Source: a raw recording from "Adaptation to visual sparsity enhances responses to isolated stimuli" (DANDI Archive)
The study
The authors image genetically targeted neurons of the motion-vision pathways in the optic lobe of living, head-fixed flies by two-photon microscopy while the fly views light and dark patterns. They ask whether and how these neurons adapt to stimulus sparsity, that is, whether contrast changes are rare and isolated or dense. The optic lobe is built of repeating columns serving neighbouring points of the visual field.

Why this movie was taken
It is one of many recordings covering several cell types and indicators, not chosen for what it shows. Mi1 neurons (ON-pathway medulla cells) of a female, 2-7 days old (R19F01_iGluSnFR), carry iGluSnFR, brighter when more glutamate reaches them. Top: fluorescence. Bottom: change from each pixel's median in the clip (grey none, white brighter, black dimmer). One optical plane, first minute of 15 min; 5 raw frames averaged per frame, about 0.38 s apart at the stated 13 frames/s (the file also carries a conflicting rate of 3). Background subtracted, smoothed, fixed contrast; no motion or bleaching correction added. Stimuli, their times and the scale are not recorded. Speckle is photon noise; paired black and white edges may be tissue motion, faint stripes stray stimulus light. The picture may be rotated or mirrored.

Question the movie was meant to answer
Does the glutamate signal at Mi1 neurons change during visual stimulation, and if so where, when and in which direction?

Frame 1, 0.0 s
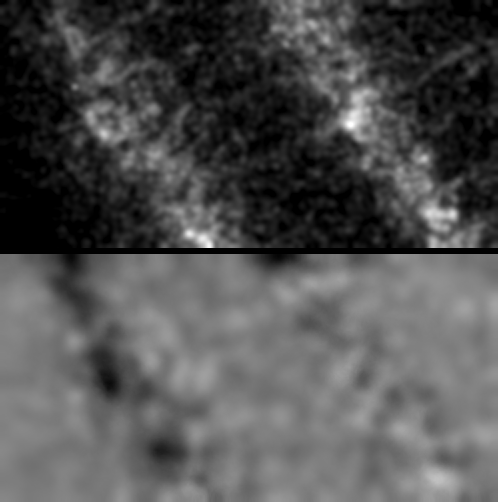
Mi1 neurons, one per medulla column, relay ON signals from the lamina toward the motion detector T4. Each sends a fibre across the medulla and arborises in a few layers; the two bright bands here are probably two such layers, with the thin oblique processes near them perhaps connecting neurites. iGluSnFR sits on the Mi1 membrane, so it reports glutamate arriving from other cells rather than Mi1's own activity. From other work, a major source is L1, which depolarises in darkness and releases glutamate; on Mi1 dendrites in layers M1 and M5 the sensor rises at light OFF and falls at light ON, and glutamate-gated chloride channels contribute to the sign inversion [PMC6845231]. The experiment probes whether this input changes with contrast, and whether dense or sparse stimulation alters it.

At the start, glutamate reads about 14% below the clip's median along one band, deepest in discrete patches, while the other band shows only weak, mixed departures. The dimming is an overall loss rather than a matched pair of edges, so displacement explains little of it. The same band also starts low in three companion recordings of Mi1 in other flies. It therefore probably belongs to the start of recording, as the laser or display comes on, and one frame cannot separate a brief drop in release from a start-up effect.

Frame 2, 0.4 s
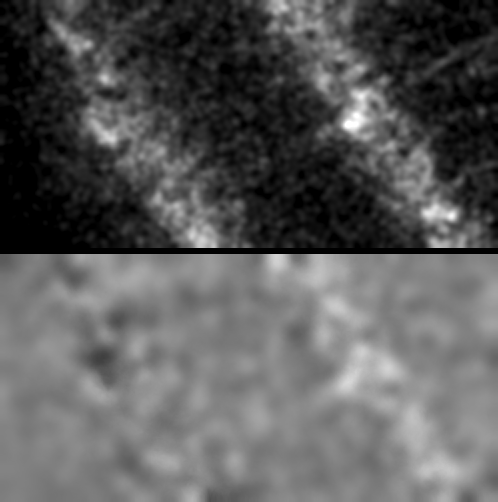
Glutamate around Mi1 now reads about 10% higher along the band that showed only weak, mixed departures before. A broad, patchy rise runs along it while its brightest spots stay in place. The second layer of three companion flies jumps by a similar amount at this same moment, so a chance focus shift in this fly is an unlikely cause. Something tied to the start of recording, such as the laser or display switching on, probably raised release there, or the first frame was recorded too dim. iGluSnFR responds within tens of milliseconds, so one frame interval is ample time for a real change.

In the other band, the layer as a whole has returned to its median, leaving only a few weakly dim patches. The arbor has moved by much less than the width of the band, so most of this recovery is a change in signal rather than tissue settling. Whether it is glutamate release resuming or the end of a start-up effect is open, and the stimulus at this moment is not recorded.

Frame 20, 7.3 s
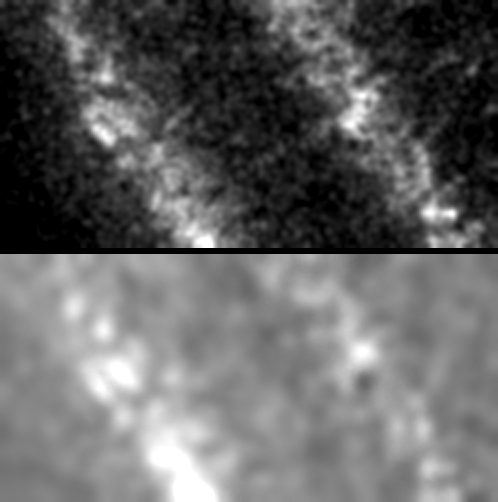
Glutamate reaching Mi1 has surged in the band that opened with dim patches, by about 30% over the whole layer. This layer dipped by about 10% at 4.2 s, rose for about a second, dipped again at 6.2 s, and has now risen along most of its length. The rise behaves as a gain in brightness of the whole arbor with almost no matching dimming beside it, so sideways movement cannot make it. The first layer of three companion flies dips at 4.2 and 6.2 s and is high near 5 and 7.3 s, weakly so in one fly at 7.3 s. Separate flies share the stimulus program but not their movements, so this is very probably a visual response. If L1 supplies this layer, brightening across many columns could produce each dip and darkening each surge, the surge inhibiting Mi1.

The other band stays above its median throughout and gains only about 3% over its surroundings in time with the surge. The surge is therefore largely layer-specific, suggesting different inputs or local control of release. A short process beside the surging band has appeared, perhaps because its own membrane also receives glutamate.

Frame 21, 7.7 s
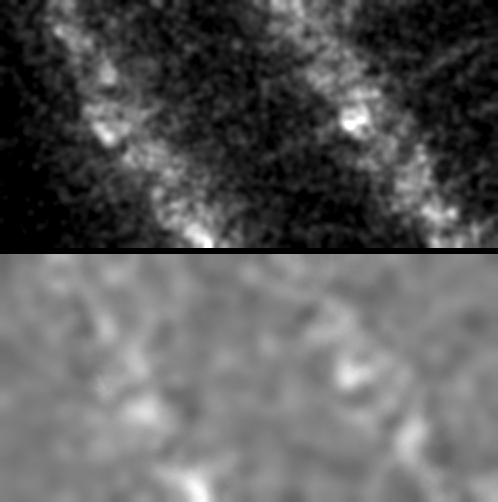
The glutamate surge at Mi1 has largely ended within one frame interval. The layer that rose along most of its length has fallen from about 30% to 10% above its median, leaving a weaker patch partway along and a stronger remnant at the end that was brightest. L1 or another input therefore probably released a brief pulse across many columns, then slowed release while diffusion and probably glial uptake cleared the transmitter. In other preparations iGluSnFR signals decay over roughly 20 to 100 milliseconds [PMC7255799], so the sensor can follow so quick a fall, which would lift inhibition from Mi1.

The other layer again keeps modest, patchy elevation, so the fall is as layer-specific as the rise. The short process beside the surging layer has vanished and the faint oblique one has reappeared. The arbor itself has barely moved between the two frames, and the first layer of three companion flies also falls at this moment, so a brief focus shift is not needed to explain the end of the surge.

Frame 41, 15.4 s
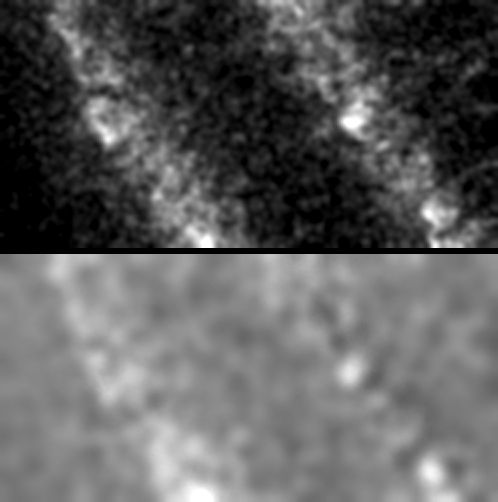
Glutamate reaching Mi1 is cycling through one layer about every 2 s. Since the surge at 7.3 s this layer has been high at 9.2 to 10.0, 11.2 to 11.9, 13.5 and now 15.4 s, and below its median at 10.4, 12.3 and 14.2 to 15.0 s. The peaks range from about 13% to 26% above the median, the largest at 13.5 s, and the dips reach about 10% below it. Most of the layer takes part in each step, including the bright knot of arbor. If L1 supplies this layer, light and dark phases filling much of the imaged visual field could slow and then boost its release, lifting and restoring inhibition of Mi1.

The first layer of three companion flies rises and falls at the same times, so the rhythm very probably follows a shared stimulus program rather than a movement of this fly, although the stimulus itself is not recorded. The other layer follows only weakly, rising about 2% with the surges. Its isolated bright spots, some paired with dark neighbours, reflect a small displacement that is far too slight to produce the first layer's swings.

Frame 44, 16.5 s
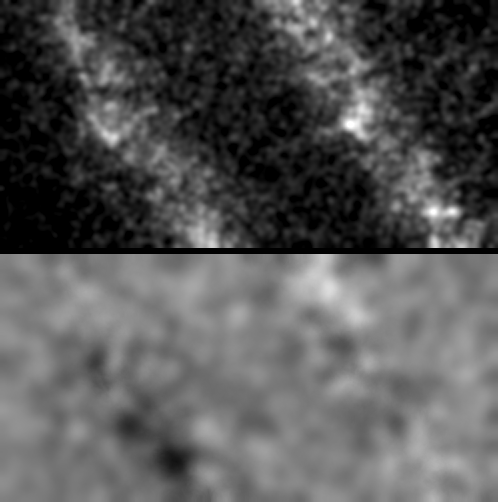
Glutamate at Mi1 has fallen again in the layer that had just surged, reaching about 8% below its median, and the fall was staggered along the arbor. Most of the layer dropped back first while the bright knot rose further for one frame. The knot then faded, leaving a remnant at the lower end, and now discrete patches sit below the median. If L1 supplies these columns, its terminals release less in this phase, as during brightening, which would lift inhibition from Mi1.

The dip comes about 2 s after the previous one began, in step with the rhythm, and the first layer of three companion flies also dips at this moment. The dim patches hug the layer's outer edge, with faint brightening on the inner side, and the arbor has shifted slightly inward since 15.4 s. Displacement therefore shapes the local pattern, but it redistributes signal rather than lowering the whole layer. The other layer's bright knots stay nearly in place and do not dip.

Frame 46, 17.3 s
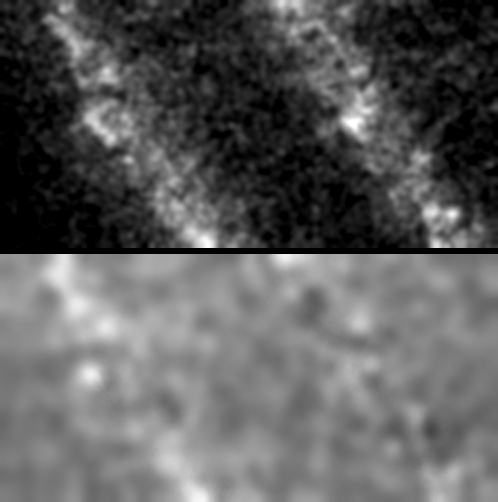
Glutamate at Mi1 has risen again in the layer that had just dipped, to about 16% above its median, completing another cycle of about 2 s. The dim patches faded within one frame as a narrow stretch near one end brightened. Now that end, a compact knot and the opposite end all exceed their medians, while the stretch between stays mixed. If L1 supplies these columns, its terminals are releasing more, as after darkening, restoring inhibition of Mi1 in some columns before others.

The knot and part of the rise lie on the outer margin, where the dimming was, and the arbor has shifted slightly outward, so movement contributes to where the patches appear. It cannot raise the total signal of the layer, which is what has changed most. The first layer of three companion flies also rises at this moment, weakly in one of them, so a shared light response remains the best explanation. The other layer's main knots barely change.

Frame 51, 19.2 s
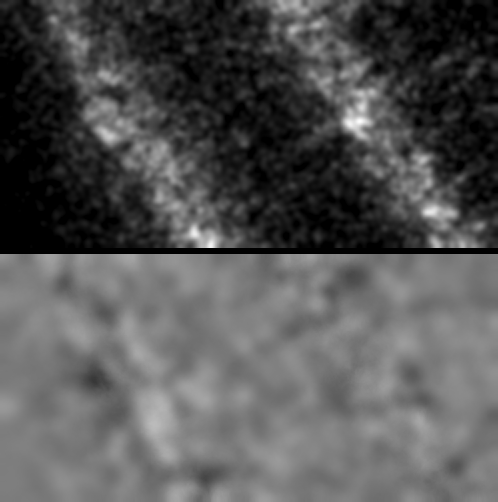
Glutamate at Mi1 has settled back toward its median in the layer that had been cycling. Most of the rise was gone within about a second, though the end that was strongest and some mid-layer patches lingered. If L1 supplies these columns, the tail could reflect release slowing at different times, but it is little larger than the frame-to-frame flicker. The next surge, due near 19.2 s on a 2 s cycle, has not come. The 2 s cycle is also missing in the first layer of three companion flies by this time, so a block of stimulation has probably ended, rather than the synapses having tired.

The arbor now shows dimming on its outer margin beside an elongated brightening on its inner side, with the bright knot's outer edge weakened. That pairing fits a small inward displacement, since the layer's total signal is unchanged. The other layer shows only scattered, brief flicker around stable knots and has now lost most of its early elevation. An oblique process faded and returned near 18.8 s without a layer-wide surge, so its visibility does not track the surges.

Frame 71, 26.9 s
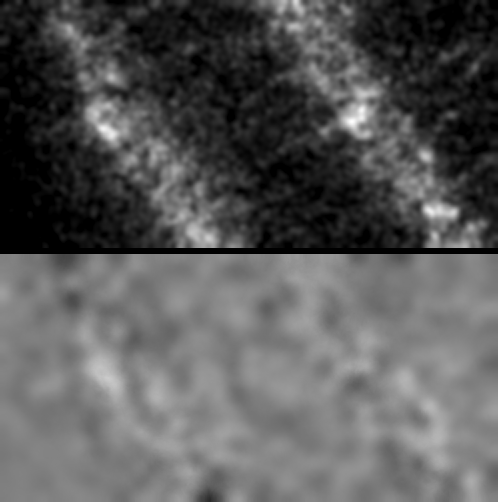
Glutamate at Mi1 stays near its median across most of both layers, with brief local changes but no layer-wide surge like those up to 17.3 s. In the layer that cycled earlier, small patches around the bright knot of arbor dimmed at shifting positions. Near 25.8 s several spaced patches fell together along the outer margin, with the layer as a whole 3 to 6% low around then, and about a second later the knot and a narrow strip of that margin rose. If L1 supplies these columns, its terminals may have paused and then resumed release, briefly lifting inhibition from Mi1. The dimming was paired with brightening on the inner side, so a small displacement also contributes.

The knot brightens nearly in place, and a stretch of the other layer also rises. A modest rise near 26.5 to 26.9 s appears in the first layer of three companion flies too, so part of it is probably driven by the stimulus. The seconds without strong change since the cycles stopped suggest steady or weak stimulation of these columns.

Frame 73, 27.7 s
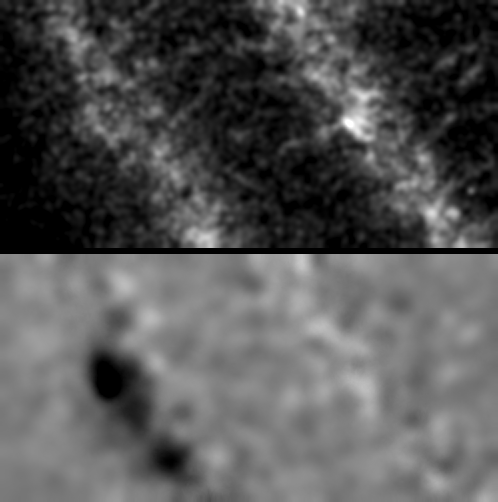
Glutamate at Mi1 falls sharply along much of the layer that cycled earlier. At 27.3 s the upper end of this layer dimmed while the knot was still visible. Within one frame interval the dimming has moved on, and the knot has lost more than a quarter of its signal, with the adjoining arbor and a separate patch farther along, while the upper end has recovered. If L1 supplies these columns, a light edge moving across neighbouring visual points could have hyperpolarised one group of terminals after another and cut their release, relieving Mi1 of inhibition there.

The loss is much deeper than the small inner-side brightening, and the arbor has hardly moved, so sideways displacement does not explain it. In three companion flies the first layer also dims in part within about half a second of this moment, which favours a shared stimulus over tilt of this fly's tissue. The other layer does not dip, and part of it rises modestly. Fine processes between the layers have become clearer, brighter by about a third, as if glutamate also reached these neurites, although a slight focus change could add to this.

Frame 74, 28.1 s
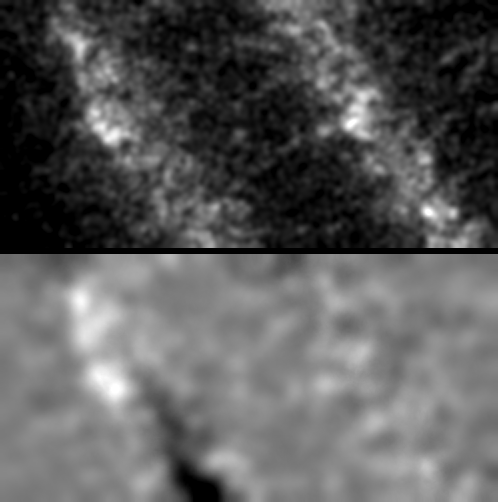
Glutamate at Mi1 rises around the knot while falling farther along the same layer, as if a front were moving down it. Dimming was at the upper end at 27.3 s, at the knot and beyond at 27.7 s, and has now reached the lower end, while the knot and the arbor toward the upper end have jumped above their medians behind it. If L1 supplies these columns, a bright feature followed by a dark one crossing the visual field could suppress release in one group of terminals after another, with a surge following, so that inhibition of Mi1 lifts and returns in sequence.

In three companion flies a bright front crosses the first layer in this same direction, from upper to lower end, within about half a second of this one. That makes a moving stimulus mapped onto neighbouring columns far more likely than rocking tissue. The arbor has moved by only a small fraction of the layer's width. The fine processes between the layers remain brighter than usual, so they may share in the glutamate. The other layer shows only scattered flicker.

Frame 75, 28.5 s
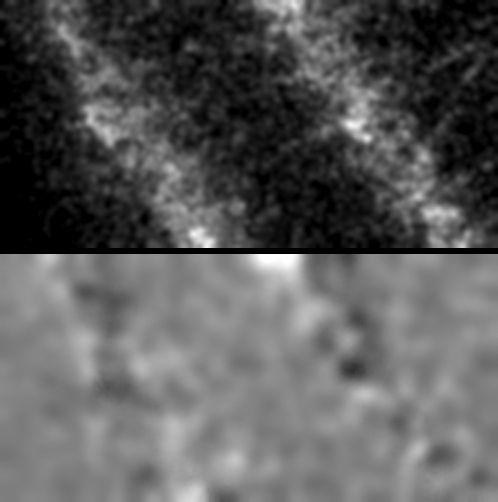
Glutamate at Mi1 has returned close to its median along the first layer, ending a sweep of about a second. Within one frame interval its far end refilled, with a compact bright spot of arbor rising slightly above its median, while the knot fell back and its inner side is now slightly dim. The weak rise at the lower end completes the order seen at the upper end and knot: first a dip, then a rise. If L1 supplies these columns, release has now passed through the same sequence from one end of the imaged stretch to the other, and inhibition of Mi1 has moved with it.

In the second layer one end brightens strongly while the opposite margin and the main knot's upper part dim. Much of both layers is brighter on the side facing the same direction, and the tissue has shifted slightly, so a small displacement probably makes the paired edges. The second layer of three companion flies also brightens near this time, so the strong end brightening may include release there.

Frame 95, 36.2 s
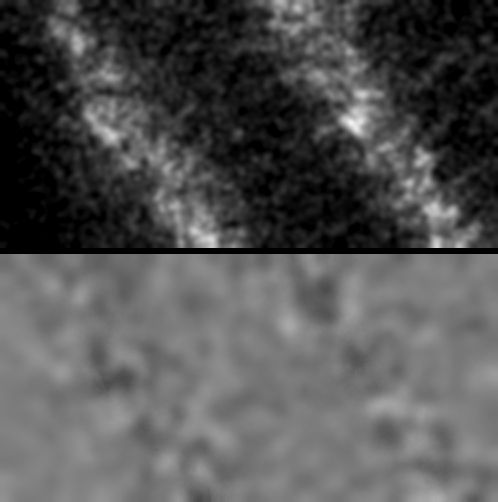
Glutamate at Mi1 has stayed fairly close to its median in both layers for about seven seconds, with no layer-wide surge or sweep. The strong brightening at one end of the second layer was gone within about a second, together with most of the paired edges. Around the first layer's knot the signal rose modestly between 28.8 and 31 s, and the second layer was about 5% up near 30.8 s. First layers in three companion flies are also modestly raised for a second or so after the sweep, so this tail is probably part of the response. The present slightly dim patches are barely larger than the flicker.

If L1 supplies these columns, its release may now be nearly steady, holding Mi1 under a constant level of inhibition, which a change-from-median signal cannot show. Brief or sparse contrast steps could also be blunted by averaging over 0.38 s. The quiet stretch fits a gap between stimuli reaching this part of the visual field, rather than an input that has stopped responding.

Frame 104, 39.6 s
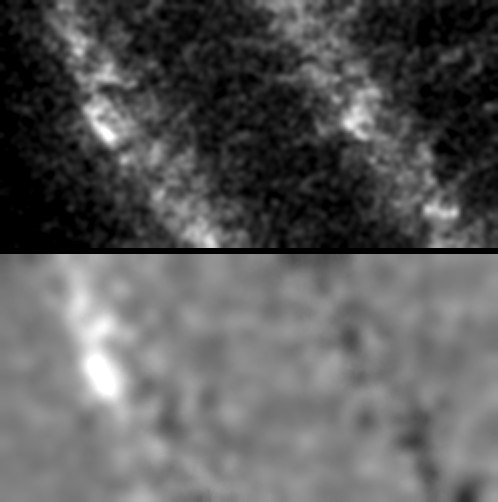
Glutamate at Mi1 dips and then surges along the first layer, ending the quiet stretch with a sweep from the lower to the upper end. Dimming built over about a second at the lower end and was deepest there by 38.5 s. It reached the middle stretch at 38.8 s and the knot at 39.2 s, as the lower end rose, and within one frame interval the knot and the arbor above it have jumped well above their medians. If L1 supplies these columns, a passing bright feature could have cut release in successive terminals, with darkening behind it driving a surge that inhibits Mi1 again.

The near-28 s sweep ran the opposite way, upper end first. In three companion flies the first layer carries a front in the same lower-to-upper direction at this time, so reversal of a moving stimulus explains the order better than rocking tissue. A small displacement accompanies the knot's loss near 39 s but not the surge. Fine processes between the layers brightened at 39.2 s, here and in the companions. The other layer shows only modest dimming, mainly toward its lower end.

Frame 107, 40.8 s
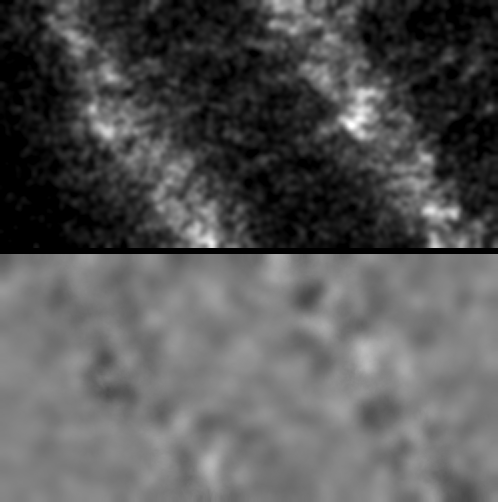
The glutamate surge around the first layer's knot has ended, lasting no longer than about one frame. By 40.0 s the knot and the arbor above it were back near or just below their medians, and only faint, shifting patches followed. If this was release from L1, it was a brief pulse that uptake and diffusion cleared quickly, so any extra inhibition of Mi1 was short. A lasting darkening would more likely leave some raised release, so a narrow feature crossing the visual field, or a transient response to a passing edge, fits best. The fronts in three companion flies are also brief and have mostly passed by now.

The fall first left weak dimming on the outer margin beside a thin brighter strip on the inner side, as if the arbor had settled slightly inward, but the layer's total signal is close to its median. The second layer's lower dimming has mostly eased, and its remaining small spots are flicker-sized, so no coordinated response appears there.

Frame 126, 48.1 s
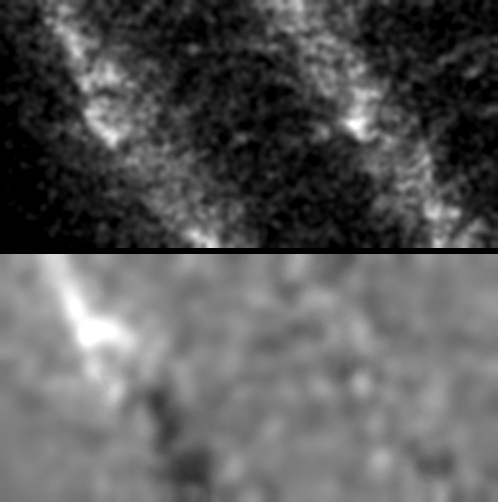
Glutamate at Mi1 now reads in opposite directions along the first layer: far above its median from the upper end down to just above the knot, and below it in the lower stretch. A front has travelled up the layer. After several near-median seconds, with slight inward displacement near 45.8 s, the lower end fell at 46.9 s and the stretch up to the knot at 47.3 s. At 47.7 s the lower stretch rose while the upper end dimmed, and the upper arbor surges now as the lower stretch falls again.

If L1 supplies these columns, a moving light-dark feature could cut and then boost release in the lower terminals before the upper ones, so that inhibition of Mi1 passes from column to column as at 39 s. In three companion flies a front crosses the first layer in the same lower-to-upper direction within about a second of this one, which favours a stimulus over tilt. The gain in the upper arbor, where a distinct patch appears, has no comparable dark flank.

The second layer shows only small patches. L1 is known to end in M1 and M5, so if these are those layers, a shared L1 signal should probably appear in both.

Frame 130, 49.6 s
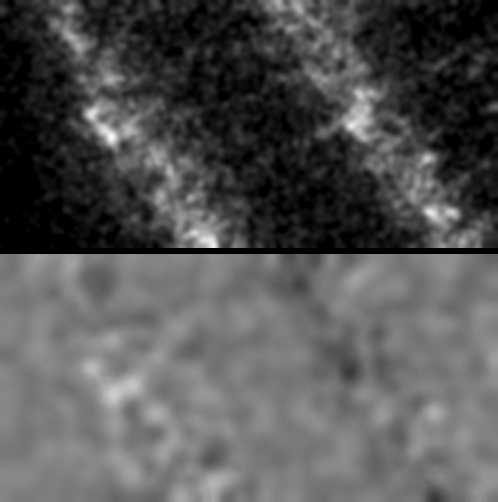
Glutamate at Mi1 has returned close to its median along the first layer, so the opposed rise and fall at 48.1 s was brief. The upper rise vanished within one frame interval, while the lower dimming broke into weaker patches and mostly cleared over about a second. If L1 supplied the rise, its release was a short pulse quickly removed by uptake and diffusion, leaving no lasting inhibition of Mi1. A stationary light-dark boundary would probably have sustained the difference, whereas a moving one leaves each column after a fraction of a second.

As the rise ended, small dim patches lay on this layer's inner side beside a brighter outer margin, and the second layer showed a similar pairing in the same direction. Both layers did shift together at 48.5 s, by a small fraction of a layer's width, so this part is displacement. The arbor around the knot and at the lower end is now modestly raised. First layers in three companion flies are modestly raised in the seconds after the front too, so slight continued release is plausible. The second layer has a weakly dim margin facing the first.

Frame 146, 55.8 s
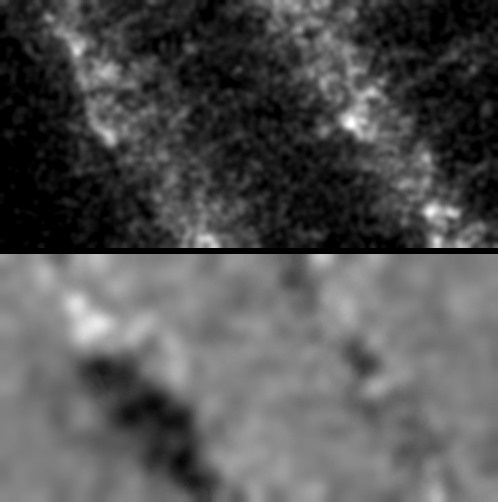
Glutamate at Mi1 again reads in opposite directions along the first layer: well above its median in the upper arbor, and deeply below it from the knot to the lower end. An outward displacement, dim on the inner side, passed near 50.8 s and the layer then stayed close to its median. From about 54.2 s dimming spread along nearly the whole layer, reaching about 15% below the median by 55.4 s, and the rise has now begun at the upper end. At 48.1 s the rise reached this end last, so this sweep starts from the other end, as at 28 s.

If L1 supplies these columns, release was held low for about a second, lifting inhibition from Mi1, and is now boosted first in the upper terminals. In three companion flies the first layer is also low around 54 to 55 s, for longer in two of them. A shared stimulus is therefore the best explanation. The layer's total loss exceeds what the very small displacement could cause, though a distinct upper strand and diffuse lower arbor leave room for slight focus change. The second layer shows only a small dim-bright pair at its knot.

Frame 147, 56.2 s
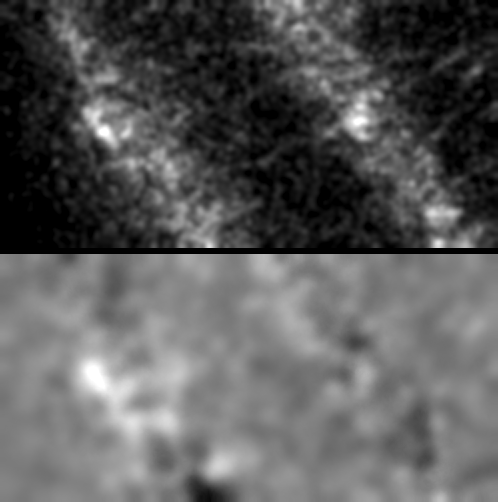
Glutamate at Mi1 has swung from a deep fall to a strong rise around the first layer's knot within one frame interval, while the upper arbor has dropped from well above its median to near it. Only the extreme lower end remains deeply dim. The rise has thus moved from the upper arbor to the knot in 0.38 s, while the lower end has yet to follow. If L1 supplies these columns, its terminals are boosting release in turn as a feature crosses the visual field, inhibiting their Mi1 partners one group after another as release eases above.

First layers in three companion flies show a front running in this same direction within about a second of this one, so a moving stimulus explains the sequence better than tissue swinging through focus. Fine processes between the layers have come into view, about a quarter brighter, as in earlier sweeps, and may share the glutamate. The knot's rise favours its outer margin, and the second layer is slightly brighter on its side facing the first, so a small shared displacement is added to the response. The knot's excess has no comparable dark flank.

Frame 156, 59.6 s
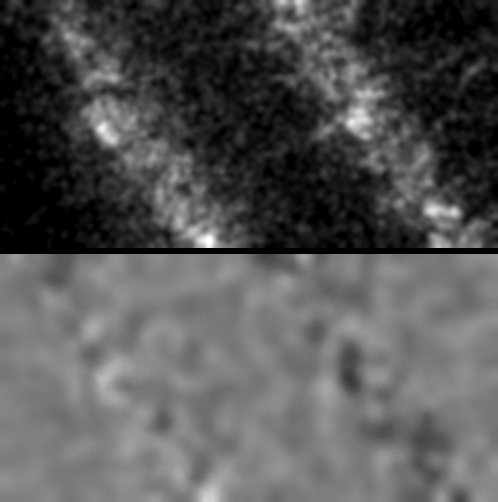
Glutamate at Mi1 has returned close to its median along the first layer. The strong rise around the knot gave way within a frame to a rise at the lower end at 56.5 s, completing an upper-to-lower sweep. By 56.9 s weak dimming lay on this layer's inner side, and near 57.7 s a rise of about 9% ran from the knot to the lower end, then broke up. If L1 supplies these columns, it released only briefly, leaving no lasting inhibition of Mi1. A small displacement around 57 s accounts for part of the later rise.

The second layer dimmed in a thin line along its side facing the first near 58.5 s, and patches in its lower half remain slightly low. It now reads about 9% below its level in the first few seconds, while the first layer stays within about 2% of its early baseline. Second layers in three companion flies fall by 6 to 11% with little change in the first, so chance drift of focus in this fly is not a sufficient cause. Bleaching, recovery from the start of recording, or a slow fall in glutamate there could each contribute.

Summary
Mi1 neurons carry ON signals through the medulla to T4. From other work, L1 releases glutamate in darkness, and the sensor on Mi1 dendrites in M1 and M5 rises at light OFF and falls at light ON [PMC6845231]. The two bands are probably two layers of Mi1 arbor, not identified here.

The first layer shows two kinds of activity. From 4.2 to about 17.5 s most of it falls and rises together about every 2 s, between roughly 10% below and 30% above its median, with peaks near 5.2, 7.3, 9.2, 11.5, 13.5, 15.4 and 17.3 s. After a quiet stretch, fronts of dimming followed by brightening cross the layer in about a second or two: from upper to lower end near 28 s, lower to upper near 39 and 47.7 s, and upper to lower near 56 s. The second layer changes by only a few percent with the cycles and declines slowly. Small displacements occur throughout but move the arbor by only a small fraction of its width.

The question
Yes: glutamate at Mi1 changes in time with what is very probably the visual stimulus, mainly in the first layer and in both directions. Three companion flies show the 2 s cycles at the same times (correlation 0.81 to 0.86 with no lag) and the fronts in the same directions within about a second of those here. Separate flies share the stimulus program but not their movements, and displacement explains almost none of the first layer's signal. Stray light would not be confined to one layer or travel along it. The cycles fit light and dark phases filling much of the imaged visual field, and the fronts fit features moving across neighbouring columns. If the source is OFF-driven, dips mark brightening and surges darkening, but the stimuli are not recorded, so the polarity is inferred. Averaging over 0.38 s blurs fast responses.

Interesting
1. The fronts reverse direction, twice running down the layer and twice up it, and in each a dip precedes the brief rise. This could be a bright feature followed by a dark one, or a dark feature whose approach suppresses release through a surround. Confidence that they are retinotopic is high; the cause of the leading dip is a guess. Stimulus timestamps and single bright or dark edges would test it.

2. The first layer responds far more than the second. L1 ends in M1 and M5, so a purely L1 signal should appear in both if these are those layers. In other work the sensor in M9/10 gave only weak rises to both ON and OFF [PMC6845231], so one band may be M9/10; Mi9, which is probably glutamatergic and contacts T4 in M10 [PMC5435463], is another possible source there. Tracing the layers in volumes and silencing L1 or Mi9 would separate these. The difference itself is clear.

3. Fine processes between the layers brighten by roughly a fifth to a third during the fronts, and similar brightening appears in the companion flies in several of them. Glutamate may reach these neurites too, though a focus change at the same time is not excluded. Confidence is moderate. The second layer's decline of about 9% recurs in the companions and could be bleaching or a slow fall in glutamate; recordings in constant darkness and of a non-binding sensor would help.

